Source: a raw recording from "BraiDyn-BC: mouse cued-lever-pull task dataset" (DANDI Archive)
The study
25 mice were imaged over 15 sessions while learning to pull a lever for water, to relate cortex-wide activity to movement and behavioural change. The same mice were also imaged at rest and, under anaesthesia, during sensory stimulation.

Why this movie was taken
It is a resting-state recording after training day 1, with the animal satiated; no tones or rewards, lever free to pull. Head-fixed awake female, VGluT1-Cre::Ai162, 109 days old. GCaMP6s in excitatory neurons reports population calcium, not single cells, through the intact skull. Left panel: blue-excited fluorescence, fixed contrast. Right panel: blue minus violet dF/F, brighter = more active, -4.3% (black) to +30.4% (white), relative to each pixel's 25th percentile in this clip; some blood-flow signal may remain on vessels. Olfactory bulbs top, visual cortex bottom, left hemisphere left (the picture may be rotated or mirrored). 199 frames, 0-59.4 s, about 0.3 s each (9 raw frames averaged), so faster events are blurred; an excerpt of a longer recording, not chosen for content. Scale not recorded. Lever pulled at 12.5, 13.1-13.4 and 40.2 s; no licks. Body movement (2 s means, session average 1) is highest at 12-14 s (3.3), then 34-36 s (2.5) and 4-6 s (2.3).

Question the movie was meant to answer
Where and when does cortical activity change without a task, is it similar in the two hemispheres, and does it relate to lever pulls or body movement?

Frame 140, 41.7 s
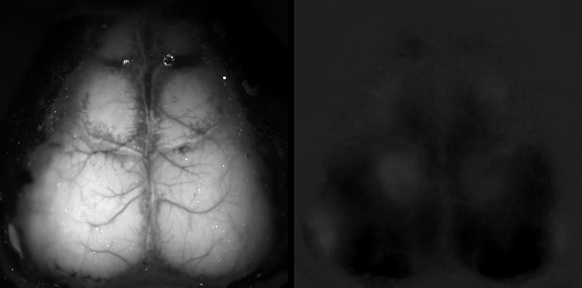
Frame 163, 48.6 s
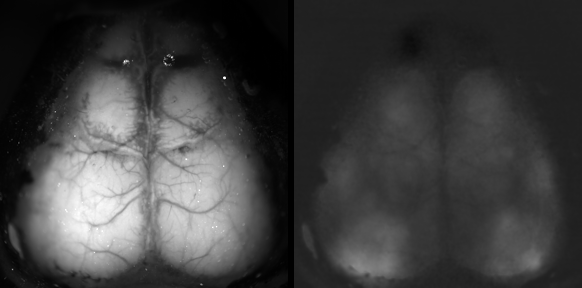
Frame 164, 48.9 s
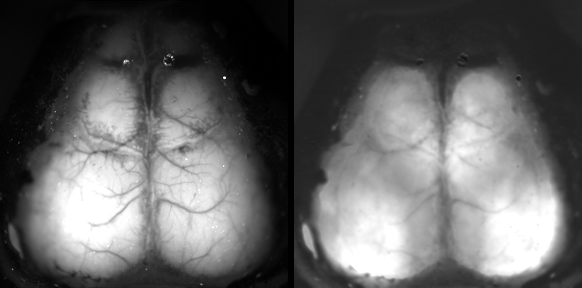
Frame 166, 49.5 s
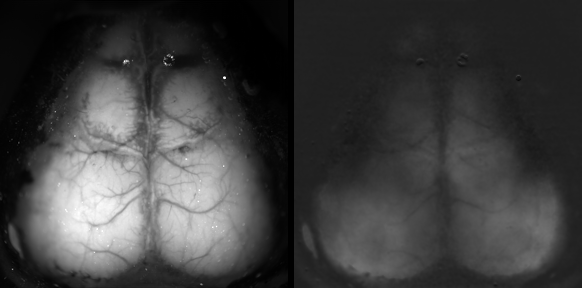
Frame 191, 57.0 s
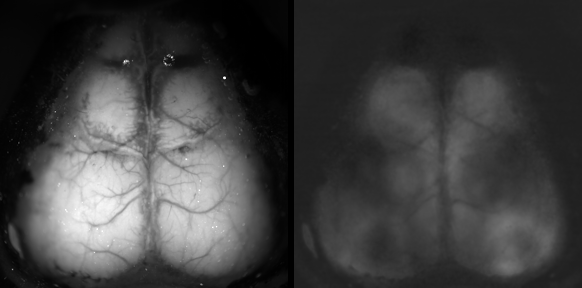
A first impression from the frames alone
Largest event occurs in stillness and collapses within 0.6 s. The cortex rises in one 0.3 s step to about 21% on average, with visual cortex clipped at the display top. It is nearly halved by 49.2 s and weak by 49.5 s. Body movement is well below average and no lever is pulled. The bulbs and glints hardly change, so the signal comes from cortex. The fall is at the quick end of published GCaMP6s decay, implying abrupt, synchronous cessation of firing. The same brief form recurs at 11.7, 22.8, 29.7 and 32.7 s. Inference: arousal or thalamic bursts are possible. Epileptiform events, known in some GCaMP6 lines but mostly other crosses, cannot be excluded.

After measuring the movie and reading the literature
Brief whole-cortex activity flashes in resting mice
A resting mouse's whole cortex lit up for about half a second and quickly dimmed; similar brief flashes appeared in one-minute clips from all four resting mice examined, so this is probably common off-task brain activity, although the recordings cannot fully exclude seizure-like events.

What cannot be tested comes first: no EEG, pupil, face video or 30 Hz trace was available, and no task clip matched the resting clips in day, age and satiety. The cause is therefore inferred.

In a mouse at rest, the whole visible cortex brightened within one 0.3 s frame at 48.9 s and fell back in 0.6-0.9 s: 4.3, 21.4, 11.9, 4.7, 0.9%. Visual cortex clipped, and right medial cortex (26.9%) exceeded left (23.5%). Bulbs and glints barely changed in the corrected panel, the image did not move, no frame was repeated, and the implied violet signal did not jump. The observation is confirmed. Averaging nine raw frames cannot create it but could hide a fast travelling wave.

It is not exceptional beyond this clip. One rule found 25 such events in 4 of 4 resting clips (9, 4, 7, 5), one larger than this (22.3%). Seventeen rose by half or more in one frame: 7/9, 1/4, 7/7, 2/5. Two task clips of the same mouse, 18-20 days later, gave none, but with the loosest SD-scaled rule they gave two each.

Stillness is true here (0.6) but not a rule: pooled movement at events was 0.85 of the clip mean against 0.99 by chance (P=0.17). The fast fall does not depend on event size (25 events), so it needs no special cessation of firing. A short volley seen through GCaMP6s, with later blood darkening (implied violet dips after 20 of 25 events), is enough.

The likeliest cause, about 65%, is the synchronized state of quiet or disengaged wakefulness. The nearest paper, PMC7758730, shows global low-frequency fluctuations suppressed by engagement; PMC6510533 shows rapid bilateral ones strongest near the midline.

Epileptiform events remain at about 15%. Size and rate overlap PMC5604087. A size gap appears in two of four resting clips, and in two mice anterior, often anterolateral, cortex led most events, as published. Against this, visual cortex led 6 of 9 events in the main mouse, maps vary between events, and the dataset authors state that their animals lacked aberrant short, large activity (Fig. S2a,b, not seen). Their statement may or may not cover resting sessions.

Only the description of these single events in four resting mice of this cross is left as new. Raw 30 Hz traces, the eye video, and same-day rest and task clips would decide.

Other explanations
1. GCaMP-line epileptiform (interictal-like) events, about 15%. For: over 10% dF/F and about 0.15 per s in the main clip, overlapping PMC5604087 (>10%, >0.1 Hz); brief, bilateral; a size gap in 2 of 4 resting clips; in one other mouse the strongest region was anterolateral in 4/7 events and anterior medial in 3/7, and anterolateral in 2/5 in another, nearer the published topography. Against: in the main mouse visual cortex was strongest in 6/9 (and 3/4 in one other mouse), where published events are usually absent or weak; maps vary; fewer in task; the authors report no such activity. The decisive width and LFP tests cannot be run: at 0.3 s binning fits allow FWHM 0.14-0.45 s.
2. NREM-like slow-wave volley in true sleep, about 10%. For: post-training, satiated, quiet from 42 s. Against: events at 54.0 and 55.8 s fall in a bin with movement 1.9; no EEG or eye data.
3. Movement or arousal drive, about 8%. Against for this event: movement 0.6-0.7. Chosen movement-linked rises (about 6.6, 15, 35 s) are slow and patchy (sd/mean 1.43 versus 0.21 for five chosen brief events), but brief and slow maps still correlate at 0.42, and a twitch or face movement could be missed by 2 s load-sensor means.
4. Artefact (lamp, motion, splice, blood), under 2%.

Processing: nine-frame averaging cannot create the event, since it only blunts fast signals, but it could make a travelling wave under 0.3 s look simultaneous and hides the true width. The 25th-percentile baseline and 1:1 violet subtraction do not create the jump (raw blue shows it), but they affect the tail. The one-minute excerpt was not chosen for content; 'largest' holds only within it, and rates rest on one minute per mouse.

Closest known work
Nearest: PMC7758730 (Jacobs 2020; opened, passages): widefield calcium; low-frequency fluctuations (3-6 Hz) are global and reduced by task engagement and reward. Same: cortex-wide fluctuations stronger off-task. Differs: spectral power at a higher frequency, not isolated single events. What is left as new: only the description of brief cortex-wide single events in four resting VGluT1-Cre::Ai162 mice.
PMC6510533 (Shimaoka 2019; opened, passages): rapid bilateral fluctuations in all areas, strongest near the midline, effects not explained by pupil. Differs: area-specific, task-centred, no isolated large events.
PMC5604087 (Steinmetz 2017; opened, passages): interictal-like events; large, brief, bilateral, >0.1 Hz. Differs: mainly Emx1-Cre;Ai93 and anterolateral; Ai162 not in the incidence table read; Slc17a7-Cre;Ai95 0/7, Slc17a7-Cre;Camk2a-tTA;Ai93 1/5.
PMC10592480 (opened, passages): bilateral resting fluctuations at low arousal, mainly anterior lateral frontal with front-back desynchronization, unlike these uniform events.
PMC9653484 and PMC11603655 (opened, passages): sleep-wake and drug studies; no matching isolated event in the passages read.
PMC6086366 (Daigle 2018): not in the open collection, unread.

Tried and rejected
Lamp flicker, motion, bleaching, repeated frames: rejected. Blood-flow origin: the implied violet signal does not jump at onset. 'Unique largest event': rejected outside this clip, a 22.3% event occurs in another mouse. 'Occurs in stillness' as a rule: not supported in any resting clip (P=0.18-0.67) or pooled (P=0.17). Size dependence of decay: none in all 25 events, replacing an earlier hand-listed 13. My earlier argument that topography excludes epileptiform events was weakened by a check (anterior or anterolateral maximum in two mice), and 'continuous amplitudes' holds in only two of four clips. Impulse-response fitting to recover width: not identifiable. Participation criterion removed: 10, 6, 7, 7 rest versus 2 and 1 task.

